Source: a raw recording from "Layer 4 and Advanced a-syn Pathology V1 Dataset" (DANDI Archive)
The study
Alpha-synuclein preformed fibrils, which seed Lewy-like aggregates, were injected into mouse primary visual cortex (V1). Neuronal calcium was then imaged there in vivo, in layer 4 at 3-6 months after injection and, in a different mouse line, at a later stage.

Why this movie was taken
It is a spontaneous activity run in live Scnn1a-Cre:GCaMP8s mouse 1160, 6 months after injection; the file does not say whether this mouse got fibrils or was a control. Two-photon imaging of GCaMP8s, targeted mainly to layer 4 excitatory neurons; it brightens when they fire and does not label aggregates. Left: fluorescence, fixed contrast. Right: same field, dF/F above each pixel's 30th percentile in this clip, black 0% to white +87%; fine speckle is noise and embossed edges are tissue motion. Imaged at 10 Hz; raw frames 243-842 of 3000, 4 averaged per frame, so 150 frames 0.4 s apart (0-59.6 s of the clip). Averaging blurs fast events. Frames rigidly aligned (largest shift 2 px), resized and smoothed; bleaching not corrected. No stimulus is stated. Scale not recorded; the picture may be rotated or mirrored.

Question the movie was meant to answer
What spontaneous calcium activity, if any, occurs in this field, in which cells, when, and how is it distributed over space and time?

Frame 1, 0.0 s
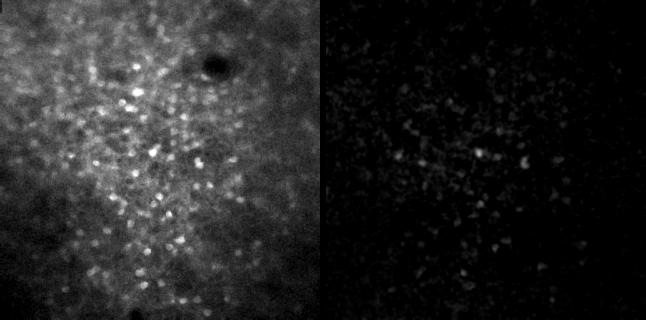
Layer 4 excitatory neurons of mouse V1 are the system here: small, densely packed cells that receive visual input from the thalamus, excite one another locally, and pass activity on to layer 2/3, with inhibitory interneurons, unlabelled here, limiting their firing. When a neuron spikes, calcium enters through voltage-gated channels and binds GCaMP8s, which brightens quickly and fades as calcium is pumped out. With no stimulus stated, firing would come from ongoing thalamic and recurrent drive, shaped by arousal. The run asks how that drive is distributed among cells. Seeded alpha-synuclein can disturb synapses and excitability in other work, but this mouse's treatment is unknown and aggregates are not labelled.

Many GCaMP-positive somata sit in a haze of labelled neuropil, thinning toward the margins where expression or focus probably falls off; the round dark gap is probably a blood vessel in cross-section. The network is now mostly quiet. A single neuron near the middle of the field is clearly above its own baseline, with a weaker crescent-shaped soma to one side and a few fainter cells scattered around, so activity is sparse, without a population-wide burst. Constantly bright somata need not be firing, since resting brightness also reflects indicator level.

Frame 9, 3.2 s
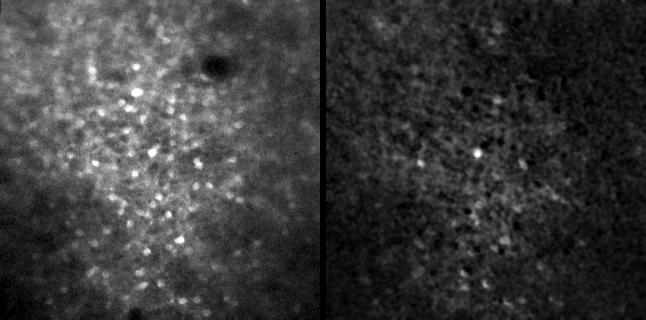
Two layer 4 neurons have become more active against a still sparse population. The cell to one side of the central neuron, slightly above baseline from the start, brightens further from about 2.0 s, is clearly bright by 2.8 s and has dimmed a little by 3.2 s, a rise and early decay that fit a short spike burst followed by calcium clearance. The central neuron, already above baseline, climbs well beyond its surroundings and is brightest at 3.2 s, so it probably fired again. Because they peak at different moments, nothing here shows that one drives the other; separate inputs or a shared depolarization would also fit. The crescent-shaped cell gives no comparable burst.

From 2.0 s a diffuse rise also spreads through the neuropil, lifting fluorescence across the field by about a fifth between 1.6 and 3.2 s. Calcium in many dendrites and axons is the likeliest source, perhaps with a change in arousal; in other work V1 neuropil varies coherently over at least 200 µm (PMC5519560). The soma-sized spots that look dark against it are brightly labelled cells that mostly gain fluorescence too, but proportionally less, as expected if they stay silent while the neuropil around them brightens.

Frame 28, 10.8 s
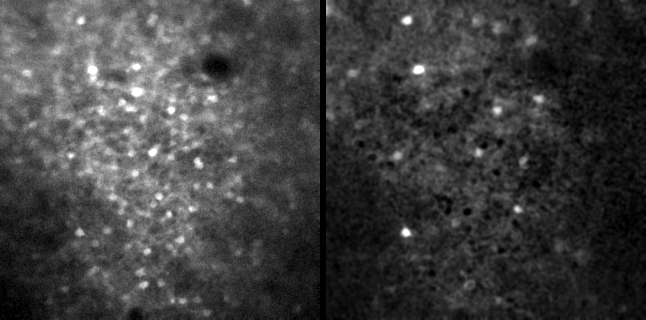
Layer 4 firing passes from one small set of neurons to another, then recruits several scattered cells close together in time. A neuron between the centre and the vessel is active at about 3.6-5.2 s, then one near the vessel at 5.2-7.2 s, while a lower-left cell gives a first, weaker burst near 5.6 s. By 9.6-10.0 s a different neuron, just below the first, is strongly bright; one near the upper margin joins it, and by 10.8 s three widely separated somata dominate, one of them the lower-left cell firing again. These are compact cells bright against unlit neighbours, which fits separate spike bursts. Their near-coincidence suggests shared thalamic or recurrent input, perhaps an arousal change, but one such grouping could be chance.

The neuropil haze grows to a peak at 5.6 s and falls away by 8.4 s. Somata and neuropil gain similar fluorescence at that peak and the image is no less sharp than afterwards, so widespread neuropil calcium explains it better than a focus change. The cell pattern departs slowly from its earlier appearance after the haze has gone, so a gradual depth shift may still dim or brighten some somata, including the central and crescent-shaped cells. The haze returns by 10.8 s, strongest in the upper left, this time with clear somatic firing.

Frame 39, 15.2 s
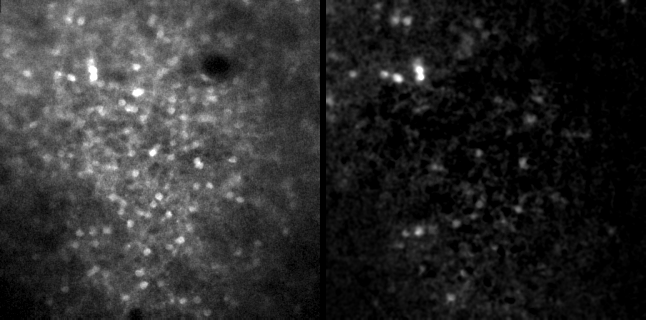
One layer 4 neuron, in the group of three from 10.8 s, keeps firing until activity gathers locally around it. Its signal stays strong from 10.8 to 15.2 s, longer than GCaMP8s needs to clear one short burst, so the cell probably fired repeatedly. Its two distant partners fade gradually, the lower one much weaker by 14.4 s, so the three did not stay coupled.

At 14.8 s two cells slightly further out and a touching neighbour become bright within about one 0.4 s frame, and a small lower-left group brightens with them. Shared thalamic input or local recurrent excitation could produce such a cluster, though no order among the cells is resolved. The cluster appears while the neuropil haze is at a peak and outlasts it when the haze falls at 15.2 s, so the cells were not merely unmasked by a clearing background. A shared drive that raised both neuropil calcium and these cells is plausible. Many other somata are somewhat dimmer here than before, which suggests a slow depth shift over the preceding seconds, but a general change of that kind would not light up one compact group.

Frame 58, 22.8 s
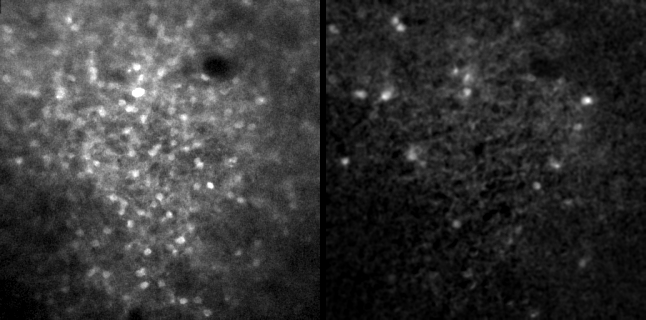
The local layer 4 cluster fades over several seconds, with a partial re-brightening, while firing moves to other neurons. Its cells are bright at 16.4-16.8 s and weaker by 17.2-17.6 s, but the outermost one rises again clearly at 18.0 s and its companions hold or rise slightly; all then decline and are nearly gone by 20.4 s. A common input that faltered, returned briefly and ended would fit, as would inhibition cutting off recurrent excitation; each cell's last spikes cannot be timed here.

By 18.0-18.4 s the brightest resting soma, or a cell touching it, is firing, along with two near the top margin, one beyond the vessel and, briefly, one in the lower field. The cell beyond the vessel fades as another nearby brightens through 20.4-21.6 s. From 21.2 s a pair just below the old cluster and several scattered cells join, and by 22.0-22.8 s two small cells beside the bright soma have also brightened. The pair occupies new positions, so the old cluster is probably not refiring.

The neuropil haze, absent at 20.4 s, returns with this recruitment, and at 21.2-21.6 s it is about twice as strong around the pair as across the opposite half. A focus shift would not easily do that, so local neuropil calcium from shared drive is the better explanation; by 22.8 s it is more widespread.

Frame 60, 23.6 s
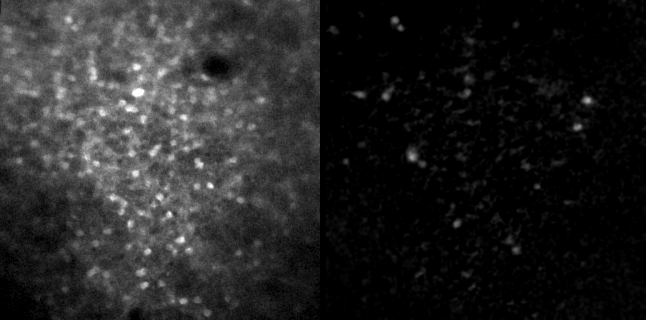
Layer 4 activity is shrinking back to a few independent neurons as the brief wider recruitment ends. The two small cells beside the bright soma lose most of their signal by 23.2 s, and several scattered cells fade with them, as expected if they stopped firing and calcium is being cleared. Not every cell follows: beyond the vessel, the strongly active neuron dims while a neighbour below it brightens at 23.2 s and stays bright, and a left-central cell holds its rise. A small group in the lower field also appears from 23.2 s. The input is therefore probably not one signal that starts and stops every cell together.

The neuropil haze thins, then drops sharply between 23.2 and 23.6 s while active somata remain distinct. Labelled somata and the neuropil around them lose similar amounts of fluorescence and cell outlines stay sharp, so calcium clearing from many fine processes, perhaps after shared drive or arousal waned, explains the fall better than a focus shift.

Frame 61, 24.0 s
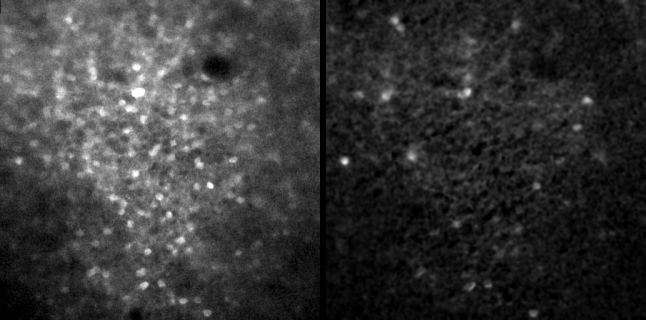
One layer 4 neuron at the left margin of the field fires abruptly while several others wind down. Only a faint spot at 23.6 s, it is among the brightest cells by 24.0 s, and its soma now stands out in the raw fluorescence among dim neighbours. So compact and fast a rise fits a spike burst, probably driven by input particular to that cell, since nothing around it lights up. The cell touching the brightest resting soma also strengthens, probably firing again. The two neurons beyond the vessel and the left-central cell weaken, and the small lower group mostly fades, consistent with calcium clearance.

The neuropil haze returns within 0.4 s of vanishing and reaches even the weakly labelled margins. The soma-sized spots that look dark within it all gain fluorescence, only less in proportion than their surroundings, and few labelled somata lose any. That favours a renewed neuropil calcium rise, perhaps with arousal, over tissue or focus movement, although embossed rims on some lower cells show that slight movement occurs too.

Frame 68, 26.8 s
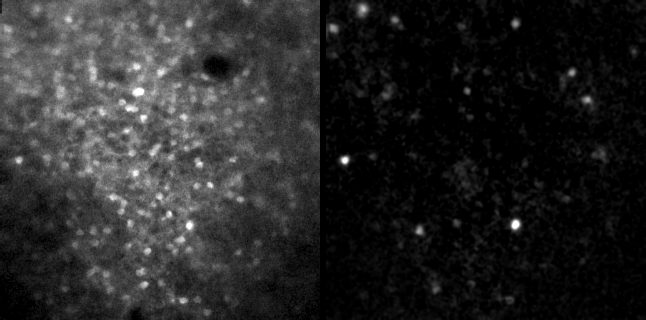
Layer 4 goes through another brief, scattered recruitment, the widest so far with about 20 compact signals at 25.6 s, which then contracts to two dominant neurons. The cell touching the brightest resting soma is strong through 25.6 s and then decays. A top-margin neuron and one in the lower field rise at 24.8 s, a neuron nearer the lower margin flashes for about one frame at 25.2 s, and by 25.6 s the lower-field cell is among the brightest, joined by neurons in the upper-left corner, beyond the vessel and in the lower left. Onsets this staggered and widely spaced fit a shared rise in excitability, perhaps from arousal or thalamic drive, that each cell follows differently, better than spread between neighbours.

The left-margin neuron stays bright throughout, so it probably fired repeatedly and was not limited to one burst. Most others fade by 26.8 s, consistent with calcium clearance.

The haze peaks at the same moment, 25.6 s, then vanishes. Soma-sized spots that look dark in it are bright resting cells that gain less in proportion, so it is mainly added neuropil calcium, rising together with the recruited somata. The two dominant cells outlast it.

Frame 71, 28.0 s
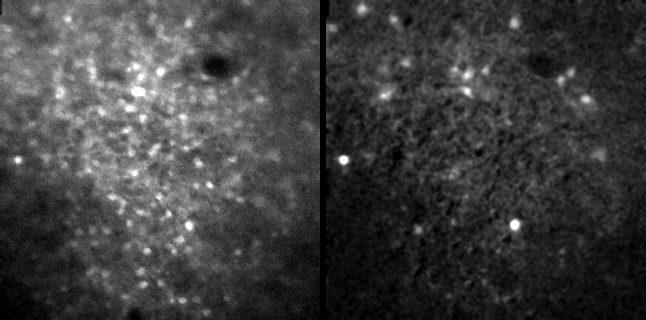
Layer 4 activity moves from a lull into a new local recruitment in the upper middle of the field. At 27.2 s the population is near its quietest, with only the left-margin and lower-field neurons strongly active. By 28.0 s several cells around and above the brightest resting soma brighten together, along with a pair to their left, while those beyond the vessel strengthen. The cell touching that soma had faded by 27.6 s, so its sharp rise is probably renewed firing. Shared thalamic or local recurrent input would explain the clustering, but the onsets fall within about one 0.4 s frame, so no order is resolved.

The two dominant neurons stay bright throughout, implying sustained or repeated firing apart from the cluster.

The haze returns faintly at 27.6 s and strongly at 28.0 s, gaining about a fifth in fluorescence. The cluster cells rise well beyond the neuropil next to them, so they are firing and not simply lifted by the haze. Silent bright somata look dark because they gain less in proportion. Neuropil calcium and the cluster thus rise together, as expected from a shared drive, though slight movement may distort the outlines of a few cells.

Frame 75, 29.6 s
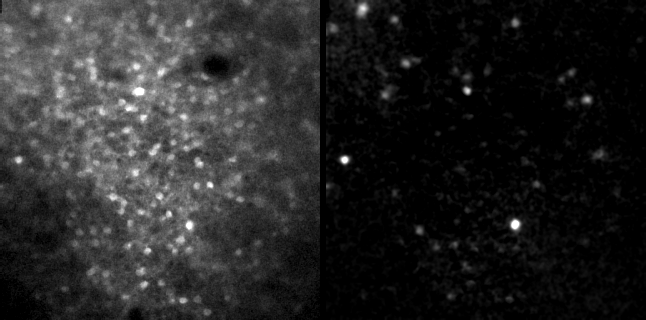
The upper layer 4 cluster breaks up cell by cell instead of shutting off together. One upper member loses about half its signal by 28.4 s, while two others decay more slowly and are weak only by 29.6 s. The cell touching the brightest resting soma climbs further, stays strong through 28.8 s and fades only partly by 29.6 s, so it probably kept firing after its neighbours stopped; any shared drive was brief or reached them unequally. To the upper left, another neuron strengthens by 28.4-28.8 s, and one in the corner is brighter by 29.2 s, while the cells beyond the vessel weaken. The left-margin and lower-field neurons remain bright, consistent with continued repeated firing.

The neuropil haze persists to 28.8 s, thins at 29.2 s and is nearly gone at 29.6 s. Somata and neuropil lose fluorescence together and the cell pattern stays sharp, which fits falling neuropil calcium better than a return of focus. Weak signals remain in the cluster cells afterwards, so their activity was more than an effect of the haze.

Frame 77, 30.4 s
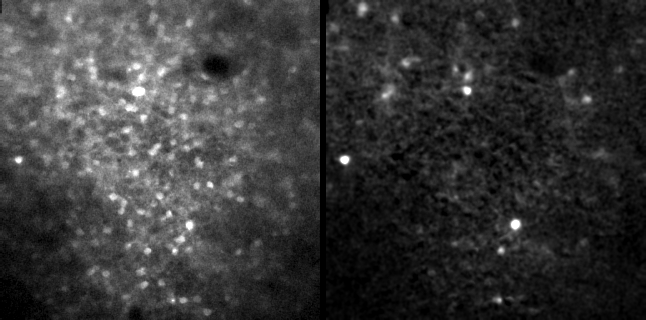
Part of the upper layer 4 cluster becomes active again while cells elsewhere wind down. The cell touching the brightest resting soma, which had partly faded, climbs through 30.0 s and is strong by 30.4 s. The neighbour just above it strengthens too, and a pair further left dims at 30.0 s and then recovers. Renewed local drive probably re-engaged some of these cells, but not as one unit. The corner and top-margin neurons are weaker than before, consistent with calcium clearance. A small cell just below the dominant lower-field neuron brightens at 30.4 s, probably a new burst, and a small spot near the lower margin appears with it, which could be a small cell or a process.

The left-margin and lower-field neurons stay bright, now for about five to six seconds, favouring continued firing over slow decay.

The haze returns at 30.0 s as cells re-engage, again with few somata losing fluorescence, so neuropil calcium probably rises with them. Embossed soma edges show that slight movement may contribute to the weakest changes, including the pair's dip and recovery.

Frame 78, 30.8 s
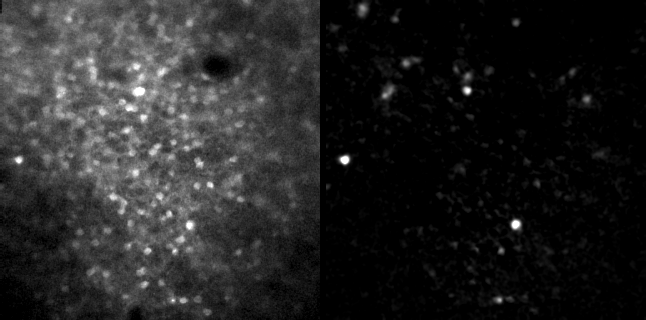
The active layer 4 neurons keep their signal while the diffuse neuropil signal collapses, so little new firing is recruited here. The left-margin and lower-field cells stay bright, consistent with continued spiking, and the cell touching the brightest resting soma dims only slightly. Its upper neighbour, the pair further left and the cells beyond the vessel also weaken, but part of that is lost background haze as well as calcium clearance in each soma. The small cell below the lower-field neuron drops to about half but is still visible, which fits a brief burst being cleared.

The haze loses about two thirds of its excess within 0.4 s across the whole field, including the weakly labelled margins, as at 23.6 s. Single cells here can lose a brief burst as quickly, so neuropil calcium could fall this fast once shared drive ends, and a focus shift is not required. The spot near the lower margin persists, so it may be a small active cell or process.

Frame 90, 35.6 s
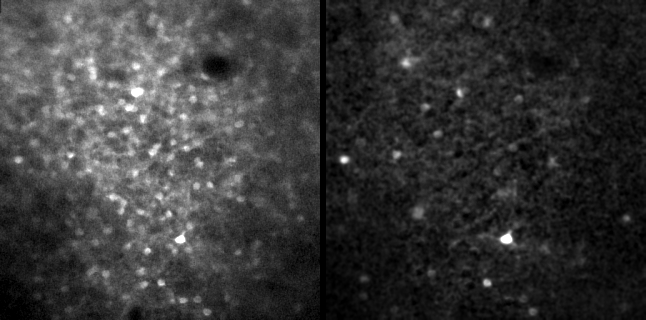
Sustained layer 4 firing passes from the dominant lower-field neuron to a close neighbour. The neighbour just below it first brightens weakly at 32.0-32.4 s, while the dominant cell is still strong, then goes dim again. The dominant cell weakens by 33.2 s and is only faint at 34.0 s, when the neighbour becomes intensely bright; it stays so through 35.6 s. The left-margin neuron keeps its place, so this is two cells, not one displaced by tissue movement. Shared input with different spike timing, or local inhibition, could explain the switch, but the early overlap argues against strict mutual exclusion and coincidence remains possible. The new cell's pointed outline and fine extensions suggest calcium in its proximal dendrites.

The left-margin neuron persists but dims in raw fluorescence, so its firing is probably slowing. The upper cluster has largely ended by 33.2 s.

At 35.6 s scattered upper-left, left-central and lower neurons light up, a new sparse recruitment. The haze, absent at 34.8 s, returns with it without somata losing fluorescence, so shared drive may raise both. A compact signal at the brightest resting soma lies on the flank opposite the cell active before, so it could be another touching cell, though a small sideways shift may contribute.

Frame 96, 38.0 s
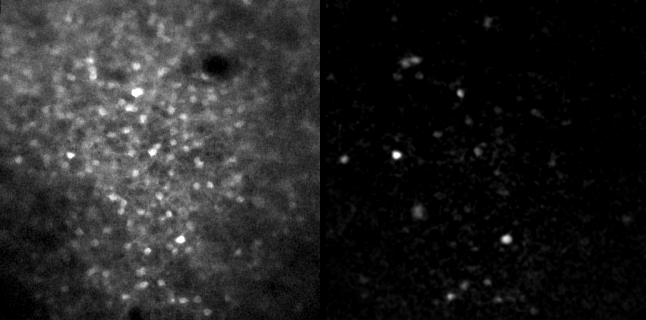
Sustained firing in layer 4 changes hands again, from the lower-field and left-margin neurons to the left-central cell. Only moderately active through 36.0 s, that cell jumps at 36.4 s, climbs to 37.2-37.6 s and is still strong at 38.0 s, so it probably fired a prolonged train. The same site was active near 8 and 11 s, so this is a neuron re-entering activity. The left-margin neuron, active since 24.0 s, meanwhile dims stepwise. The pointed lower-field cell stays strong to 37.6 s and then weakens, while its fine extensions fade earlier, fitting a slowing spike rate with calcium clearing first from thin proximal dendrites. The overlap argues against a simple off-on switch; competition through inhibition is possible, but independent timing is enough.

The compact lower cell fades by 36.0 s, while a small group near the lower margin emerges at 37.6-38.0 s. The touching upper-left pair persists.

The haze rises from 36.4 s and drops steeply at 38.0 s. The signal beside the brightest resting soma survives that drop, so a touching cell is probably active there.

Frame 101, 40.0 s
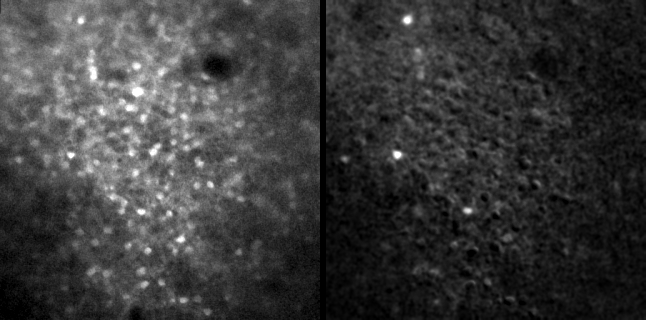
Layer 4 drops to its sparsest state yet, then begins a new recruitment at other sites. By 38.8 s the touching upper-left pair and the cell beside the brightest resting soma have nearly faded, leaving mainly the left-central and lower-field neurons. Their dimming is partly shared with the background, so not all of it is calcium clearance. The two then diverge: the lower-field cell keeps weakening until it is hard to distinguish at 40.0 s even as the background rises, so its long train has probably ended, whereas the left-central cell stays bright and is probably still firing.

A lower-middle neuron brightens at 39.6 s. A neuron near the upper-left corner, faint then, becomes intense by 40.0 s and stands out in raw fluorescence, fitting a spike burst. It is the same soma that led the group of three near 10 s, so a neuron can fall silent for over twenty seconds and be recruited again. Shared arousal or thalamic drive could link these cells, but so could chance.

The haze surges at 40.0 s, adding about a fifth to neuropil fluorescence while no labelled soma loses signal, so neuropil calcium probably accounts for most of it. Embossed soma edges show that the tissue also moved slightly, so weak gains in the upper-left column of cells are uncertain.

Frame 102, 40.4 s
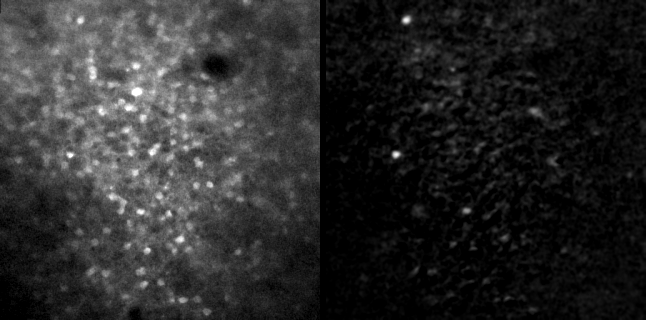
The wider layer 4 recruitment suggested at 40.0 s does not develop: the population falls back to a few active neurons within 0.4 s. The upper-left corner neuron and the left-central cell stay far above baseline and only modestly dimmer, while the lower-middle neuron weakens more. Since the background falls too, this dimming is only partly calcium clearance. Whether the corner cell is decaying from one burst or still firing cannot be told from one frame, whereas the left-central cell, strong since 36.4 s, probably still receives drive or spikes repeatedly. A soma below the vessel is faintly above its surroundings despite the falling haze, perhaps weak new firing.

The upper-left column of cells and a faint cell near the left margin nearly vanish along with the haze, so their weak gains were mostly shared background. Somata and neuropil lose fluorescence together, which fits falling neuropil calcium. Streaked soma edges persist, so slight tissue movement distorts the weakest signals, but it does not explain a change this large and uniform.

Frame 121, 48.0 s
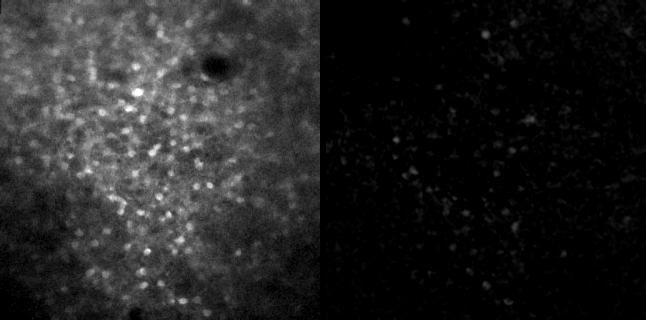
Layer 4 firing passes to a few new neurons, then fades into the quietest state so far. The upper-left corner neuron dips near 42.4 s but is as bright again at 44.0 s, too long for one decaying burst, so it probably kept spiking or fired anew; it then weakens and is barely visible at 48.0 s. The left-central cell loses perhaps half its signal by 42.4 s, holds through 44.0 s and is almost gone by 46.4 s, as if its train slowed before ending.

A neighbour just below the left-central cell brightens at 43.6-44.0 s. By 45.6 s, a top-margin neuron, one in the upper-left column and one at the far right margin have joined; the column cell is a member of the cluster from 14.8 s, so it is firing again. Such widely spaced cells could share a brief arousal or thalamic drive, or fire independently.

By 46.8 s the haze and nearly all somatic signals have collapsed, which fits calcium clearance from neuropil and cell bodies together. The haze flickers back at 47.6 s without recruiting cells, and the small, weak somatic signals at 48.0 s show no clear new burst.

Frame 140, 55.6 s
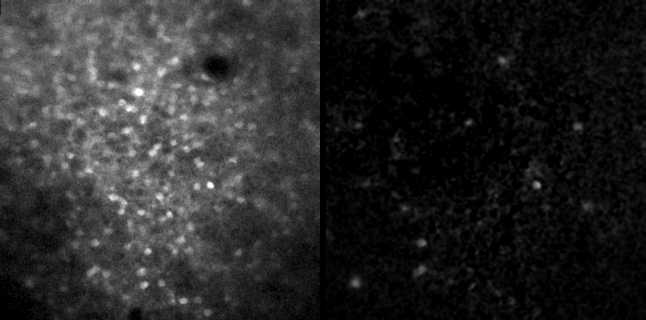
Layer 4 stays sparse, with activity passing between single neurons before a loose lower-left recruitment begins. A soma below the vessel, weak at 48.0-49.2 s, is intense at 49.6-50.0 s and decays through 50.4 s; it stays bright after the neuropil haze of 49.6 s has vanished, so brightening of the whole tissue cannot explain it. It probably fired a short burst, and only a weak signal remains by 52.0 s. The left-central neuron flickers on with it at 49.6 s and is gone by 50.4 s.

Another neuron, right of centre and further below, also active near 22 s, is strong at 51.6-52.0 s, dips by 53.6 s, is strong again at 54.4 s and partly fades by 55.6 s. Its raised raw fluorescence and steady position support repeated firing. A neuron near the left margin and one at the lower left join at 54.0-54.4 s. The first then fades, while two more lower-left cells appear by 55.6 s, perhaps through shared local input, with no order resolved.

The haze returns at 52.0 s with no somata losing fluorescence, again a neuropil calcium rise more than a focus change; arousal could accompany it, but no population burst follows.

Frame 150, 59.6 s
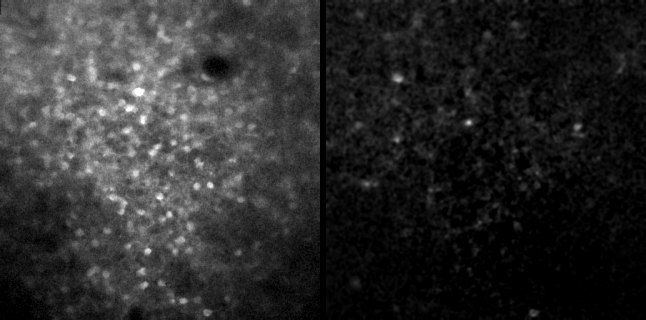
The loose lower-left recruitment does not build. Its layer 4 neurons fade to near baseline by 57.6 s, and firing passes to single cells elsewhere. A neuron a short way below the brightest resting soma, faint at 55.6 s, is intense by 56.4 s and still strong at 56.8 s while the neuropil haze is nearly gone, so this is a spike burst and not a background effect. Its signal then declines slowly but remains at 59.6 s, probably sustained by further spikes. A neuron below and beyond the vessel peaks at 58.0 s, and the lower-field neuron that dominated from 24.8 s brightens weakly again at 58.0-59.2 s.

At 59.6 s an upper-left neuron, faint at 58.4-59.2 s, brightens and stands out in raw fluorescence, as a probable new burst. It is a member of the cluster from 14.8 s that was also active near 45.6 s. Haze returns around it but spares the lower field, which suggests local neuropil calcium, though a tilt in focus is possible.

The clip thus ends as it began: sparse, mostly asynchronous firing, with neurons dropping out and some re-entering, occasional loose groupings and no clear population-wide somatic burst.

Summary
Layer 4 excitatory neurons of V1 combine thalamic and mutual excitation under inhibitory control. When they spike, calcium entry brightens GCaMP8s, and the signal fades as calcium is cleared. Without a stated stimulus, a small set of neurons fired at any moment while most stayed near baseline, from almost no compact signals near 47 and 50.8 s to about 20 near 11-15 and 25.6 s. A central neuron was active at 0-3.2 s. A local group appeared together at 14.8 s, partly re-brightened at 18.0 s and was gone by about 20.4 s; scattered recruitments followed near 22.8, 25.6 and 28.0 s. The left-margin neuron fired from 24.0 s into the late thirties, overlapping with two adjacent lower-field neurons that changed over near 34.0 s. The left-central neuron was strong at 36.4-40.4 s and the upper-left corner neuron at 40.0-44.0 s. Some cells were used again: the corner neuron also fired at about 9.6-15 s, the left-central one near 8 and 11 s, and one member of the 14.8 s group at 45.6 and 59.6 s. The left-central cell at 23.6 s sits closer to the midline than the one at 40.0 s, so they are two neurons. A neuropil signal rose and fell across the field by about a fifth, mostly as widespread calcium in fine processes.

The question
The movie answers this largely. Spontaneous calcium activity clearly occurs: compact somata rise far above unlit neighbours at 29.6 s (left-margin and lower-field cells) and 40.0 s (corner, left-central and lower-middle cells). Somatic activity is sparse, spread across the labelled field and mostly asynchronous, with loose groupings near 10.8, 14.8, 22.8, 25.6 and 28.0 s and no clear population-wide burst. Neuropil activity, by contrast, fluctuates across the whole field, and more cells tend to be active when it is high. At 23.6 and 29.6 s the neuropil signal is low, so somatic firing is most secure; embossing at 40.0 s makes weak signals doubtful, and a slow depth shift at about 6-16 s makes weak changes then less certain. Single spikes, onset order and causes are unresolved. Neurons firing through most of the clip would raise their own baseline and be missed. Treatment is unknown, so nothing here bears on alpha-synuclein.

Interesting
1. Single neurons stay active for many seconds while their neighbours stay dim, as the left-margin cell does from 24.0 s, whereas another cell loses half a burst within 0.4 s at 25.2-25.6 s. Sustained private drive or altered excitability could explain the long ones. I am confident that the signal is prolonged, less so of its cause. Faster imaging with targeted electrophysiology would test it, and known controls would show whether it relates to pathology; fibril-seeded mice had raised spontaneous layer 2/3 activity in somatosensory cortex in other work (PMC8643497).

2. Adjacent lower-field neurons exchange dominance near 34.0 s. Local competition through inhibition is possible, but the second cell first brightened at 32.0-32.4 s while the first was still strong, and one exchange may be chance. Their correlation across all 3000 frames, then single-cell optogenetic stimulation while imaging the other, would test it.

3. Neuropil surges sometimes recruit many somata, as at 25.6 and 28.0 s, and sometimes few, as at 40.0 s. Somata and neuropil brighten by similar amounts and hardly any labelled soma dims in the surges after about 20 s, so focus change is an unlikely main cause. The neuropil may carry shared thalamic, recurrent or arousal-linked input that only some cells convert to spikes; confidence in that is moderate to low. Pupil and locomotion recordings with a calcium-insensitive second fluorophore would test it.

